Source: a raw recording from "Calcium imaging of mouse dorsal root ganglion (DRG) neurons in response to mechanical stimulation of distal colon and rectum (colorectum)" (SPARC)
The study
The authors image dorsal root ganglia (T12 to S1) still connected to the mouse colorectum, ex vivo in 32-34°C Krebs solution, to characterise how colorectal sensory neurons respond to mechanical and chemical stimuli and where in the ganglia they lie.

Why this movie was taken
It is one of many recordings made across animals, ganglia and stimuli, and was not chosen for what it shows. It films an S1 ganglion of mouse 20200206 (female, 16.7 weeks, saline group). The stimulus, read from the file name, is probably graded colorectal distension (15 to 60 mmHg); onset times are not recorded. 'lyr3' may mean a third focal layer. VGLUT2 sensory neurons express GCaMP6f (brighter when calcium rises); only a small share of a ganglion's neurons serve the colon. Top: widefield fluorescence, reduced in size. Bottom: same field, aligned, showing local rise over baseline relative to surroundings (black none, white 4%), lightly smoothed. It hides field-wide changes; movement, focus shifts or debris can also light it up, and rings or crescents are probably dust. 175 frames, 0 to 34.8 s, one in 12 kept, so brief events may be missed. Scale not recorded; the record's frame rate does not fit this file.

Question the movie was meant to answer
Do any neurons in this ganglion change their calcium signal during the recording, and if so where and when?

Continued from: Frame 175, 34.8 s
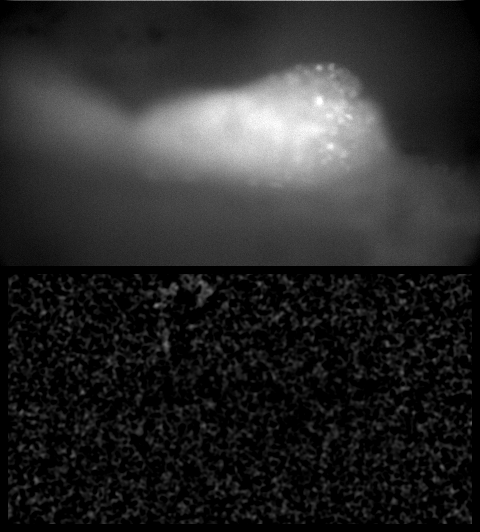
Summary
This S1 ganglion holds sensory somata whose distant endings, in the minority serving the colorectum, convert gut stretch into spikes. Spikes invading a soma admit calcium, which GCaMP6f reports. Most resolved somata keep their resting glow throughout.

The ganglion itself is displaced four times, at about 5.8, 12.2, 18.6 and 25.2 s, for nearly 5 s each and farther every time, returning at 10.6, 17.0, 23.5 and 30.0 s. This matches the 5 s distension steps of 15, 30, 45 and 60 mmHg used in this type of preparation (PMC6513768), so movement probably marks the stimulus. A small, sharp site beside a bright soma in the lower cluster brightens by about 3–4% from 6.4 s, fades over a second after the first return, brightens equally at 12.4–13.4 s, fades while the second displacement is still held, is silent in the third and answers briefly at 25.6–26.2 s. A broad patch inside the margin responds mainly in the first displacement; a separate one nearer the tapering end is moderate in the third and strongest near 27.2 s. A deeper site is raised in the second, third and fourth. All end near baseline.

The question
Yes, probably. The best case is the small neuron beside the bright soma (6.4–11.4, 12.4–14.4 and, weaker, 25.6–26.2 s). Its rise survives motion correction, its neighbours do not follow, it falls while the ganglion is still, and it does not grow with the size of the displacement. The two marginal sites (6.0–11.5 s with a weaker return near 19.2 s; 19.6–21.4 and 25.8–31.2 s) and the deeper site are probable neurons out of focus: in companion distension recordings of this ganglion at other focal depths the same places light up as sharp, soma-sized spots. Weaker candidates are a site beside the deeper one (0.4–2.6 s, before any displacement, and 20.2–21.6 s), a lower patch, and two small spots at the blunt end (15.0–17.6 and 16.4–17.0 s). The patch at the edge at 23.6–24.0 s is probably movement, and the arcs from 25.4 s are dust. Pressure was not recorded, so the link to distension is inferred. Missed frames and unsampled depths mean that silence elsewhere is not shown.

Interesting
1. The small neuron answers the first two steps equally, skips the third and answers the fourth briefly. Confidence that it is a neuron is fairly high; why it fails is a guess. Its ending may adapt or fatigue, or spikes may be missed by the sampling. At another focal depth the same place is active in all four periods, which argues against a fixed upper limit. Repeated steps in shuffled order, with all frames kept, would test this.

2. The two marginal cells are neighbours with different preferences here, one strongest in the first step and the other in the fourth. They could differ in threshold, but both respond from the first step in a companion recording, so focus or history may matter more. Volumetric imaging with recorded pressure would separate these.

3. The ganglion's own jumps form an unplanned record of the stimulus. Their timing and growing size make distension pulling the nerve the likeliest cause. The tissue outside also rearranges, but not only at the jumps, so gut contraction or bath flow may add to it. Recording pressure with a calcium-insensitive reference label would test both.

